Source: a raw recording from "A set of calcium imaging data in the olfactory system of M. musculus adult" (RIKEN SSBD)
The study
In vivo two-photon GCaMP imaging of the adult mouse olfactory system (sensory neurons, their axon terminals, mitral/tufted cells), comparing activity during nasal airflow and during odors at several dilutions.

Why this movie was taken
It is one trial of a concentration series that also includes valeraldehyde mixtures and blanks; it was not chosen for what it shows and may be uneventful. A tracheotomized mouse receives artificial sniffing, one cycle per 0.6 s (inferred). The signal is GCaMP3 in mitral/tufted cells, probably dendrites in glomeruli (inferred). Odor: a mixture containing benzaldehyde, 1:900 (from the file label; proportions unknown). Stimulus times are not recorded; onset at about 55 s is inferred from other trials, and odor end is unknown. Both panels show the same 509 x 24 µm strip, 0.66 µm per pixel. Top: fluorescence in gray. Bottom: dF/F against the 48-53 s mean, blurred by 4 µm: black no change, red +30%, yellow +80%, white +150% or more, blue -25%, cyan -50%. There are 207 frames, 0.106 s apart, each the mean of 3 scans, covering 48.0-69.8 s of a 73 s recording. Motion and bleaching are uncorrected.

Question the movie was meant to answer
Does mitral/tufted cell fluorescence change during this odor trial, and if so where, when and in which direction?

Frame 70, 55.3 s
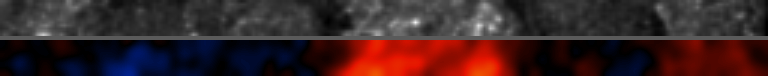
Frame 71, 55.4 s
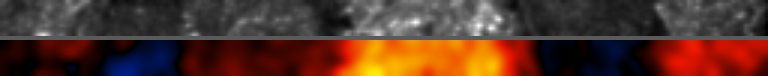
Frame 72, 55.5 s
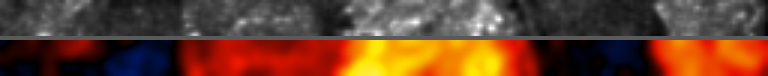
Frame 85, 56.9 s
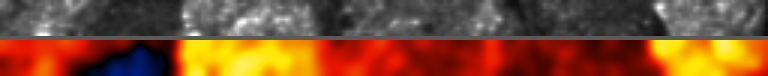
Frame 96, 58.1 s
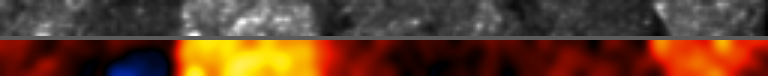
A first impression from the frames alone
First responder goes nearly silent during odor, then is re-excited for over 7 s after the other responses collapse. Seen: mid-strip dendrites jump at 55.3 s, peak near +87% at 56.0 s and are almost at baseline by 58.1 s while the neighbour before the gap stays near +100%. About 1 s after the shared decline (about 61.4 s) they jump again at 62.5 s, build over three sniffs to about +60%, and still pulse at +47-53% at 69.8 s. The second phase is sniff-locked, so it looks like renewed sensory drive rather than slow calcium clearance or a single rebound burst. The notes report that other trials show sustained excitation at low dose and collapse at high dose. Inference: a sensitive glomerulus could be shut down by strong odor (receptor desensitisation, depolarisation block of axons, or presynaptic inhibition) and respond again as concentration falls through its working range, so the late phase would read residual odor. A post-inhibitory circuit state is the main alternative.

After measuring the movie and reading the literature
A silenced smell unit reactivates after odor ends
One smell-processing unit in a mouse's olfactory bulb responds first to a strong odor, falls almost silent while its neighbor stays active, then becomes active again for at least seven seconds after the main responses collapse; a late return was seen in all four odor trials examined and not in the one blank, but its cause is untested.

The cause is untested: nobody recorded odor in the nose or sensory-axon activity here, and no dose was repeated in the movies I opened. What is seen is the following.

The movie shows a row of glomeruli, each collecting mitral/tufted dendrites that serve one receptor type. The mid-strip one (G4) does what the first reader described. It crosses threshold first (55.30 s), peaks at +86%, and is down to +6% by 60-61 s while its neighbor G3 holds at +85%. After the neighbors collapse, G4 starts again at about 62.3 s, climbs over three sniffs to +61%, and ends at +50%. Drift, duplicates, saturation, display and spill do not account for it.

A late phase follows in 4 of 4 odor trials and 0 of 1 blank. Near-silence during odor occurs in 3 of 4; at valeraldehyde-mix 1:8100 G4 stays at +51%. Late size is +28% (1:8100), +82% (1:300) and +9% (1:100), with +42% for the benzaldehyde mix 1:900.

Is this renewed odor drive? I tested timing within the sniff. Late G4 pulses come earlier than pre-odor pulses by 6, 19, 66 and 94 degrees at 1:8100, 1:900, 1:300 and 1:100; the method returns 0-3 degrees on injected unshifted pulses. Earlier excitation at higher concentration is established (PMC6306510), so lingering odor fits G4.

Much speaks against the simple version. The dose order holds in 1 of 4 glomeruli tested. The shift relaxes with time in 2 of 3 trials and grows in the third. After 1:100, G3 and G6 look as they do during 1:8100, yet G4 is far weaker than during 1:8100. At 1:8100 G4 was never shut down, yet it goes quiet for about a second and returns at airflow timing. G5 switches on only after odor at 1:8100. These need a memory of the odor period, and keep a purely circuit-based after-effect alive.

I commit to lingering odor acting on a recovering unit at about 45%, and circuit after-effect alone at about 38%. Receptor block and bulb inhibition cannot be separated.

The nearest opened paper is PMC11908152: sensitive mitral/tufted glomeruli that lose response at high dose. Off and rebound activity near glomeruli is also known (PMC3578271). What remains new, in passages read, is the long sniff-locked return and its dose order in one glomerulus of one mouse. The source paper could not be opened and may plot these traces. Doses of two mixtures are compared in one series; within valeraldehyde alone the phase order is 3 of 3.

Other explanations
1. Post-odor circuit state only (rebound, lifted lateral inhibition, potentiated airflow drive), about 38%. For: the late phase occurs at 1:8100 without prior shutdown, after a silent trough, at baseline phase. G5 is silent during odor at 1:8100 (+2%), then comes on at 62.07 s (+16%). After odor at Val 1:300 and 1:100, G5's pulses are about half a cycle from its odor pulses, 2 of 3 trials with odor pulses; at Bz 1:900 they are not. G2 loses its pulses in odor and regains them larger. Phase shifts without dose order in G5 and G6 also suit circuit timing. Against: it does not by itself predict the dose-ordered phase in G4 or a rise lasting over 7 s. A graded circuit after-effect could produce both, so phase does not exclude it.

2. A slower mixture component arriving or clearing differently, about 8%. Proportions unknown; both mixtures give the pattern.

3. Second delivery or valve artefact, about 5%. Against: half-rise times span 1.4 s across trials; the blank is flat.

4. Calcium clearance, motion, bleaching, display or spill, about 2%. Against: new upward sniff steps; at 1:8100 G4 rises while G3 is at -6%. Drift up to 1.5 px (1 um) at Val 1:100; one registration value there (142 px) is a failed match.

Other or mixed causes: about 2%.

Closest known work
Nearest: PMC11908152 (opened): mitral/tufted glomeruli of awake mice that rise then fall with concentration, more so in sensitive glomeruli, explained by inhibition. Same: a sensitive unit loses response at high dose. Different: it says the fall is not rapid adaptation, and the passages I read describe no second post-odor phase. Left as new: the long, sniff-locked return after odor in the same first-responding glomerulus, and its dose-ordered size and phase.

PMC3578271 (opened): juxtaglomerular OFF responses, and rebound after inhibition in 4 of 7 neurons; 2% of responding glomerular regions had OFF responses. Same: excitation at odor end. Different: OFF responses transient; no sniff phase in passages read.

PMC8059884 (opened): glutamate input to mitral/tufted cells can be transient, prolonged past offset, or facilitating. Different: no collapse then return in passages read.

PMC6306510 (opened): earlier excitation at higher concentration; supports the logic of the phase test only.

PMC9925048 (opened): locust receptor neurons with delayed and offset firing patterns; another animal.

PMC5517565, PMC5890244, PMC6175855 (opened): nothing comparable in passages read.

From memory, untested: depolarization block of insect larval receptor neurons with firing returning as odor falls; a title search did not return it.

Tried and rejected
Motion, duplicate frames, saturation: none explains the effect. Spill from the neighbor: rejected by 1:8100. Blank drift: at most about +6%. Processing: the 48-53 s baseline division, blur and fixed colors cannot make a rise that the blank lacks; averaging 3 scans (0.106 s, about 64 degrees of the sniff) limits single-sniff timing, but the same averaging applies to all trials, and injected pulses return 0-3 degrees. The excerpt ends at 69.8 s, so how the late phase ends is unseen. Simple amplification of airflow pulses: rejected for Val 1:300 and 1:100 in G4, weakly for Bz 1:900, not for 1:8100. Memory-free read-out of concentration: rejected by G4 against G3 and G6 at Val 1:100. "Shutdown is required for the late phase": rejected by 1:8100. General dose-ordered phase across glomeruli: rejected, 1 of 4. General relaxation of phase: 2 of 3. Gray-panel dF/F overstates size about twofold through the display black level, so color-panel values are used. First registration run failed on a software argument, repeated; one search refused at the limit.

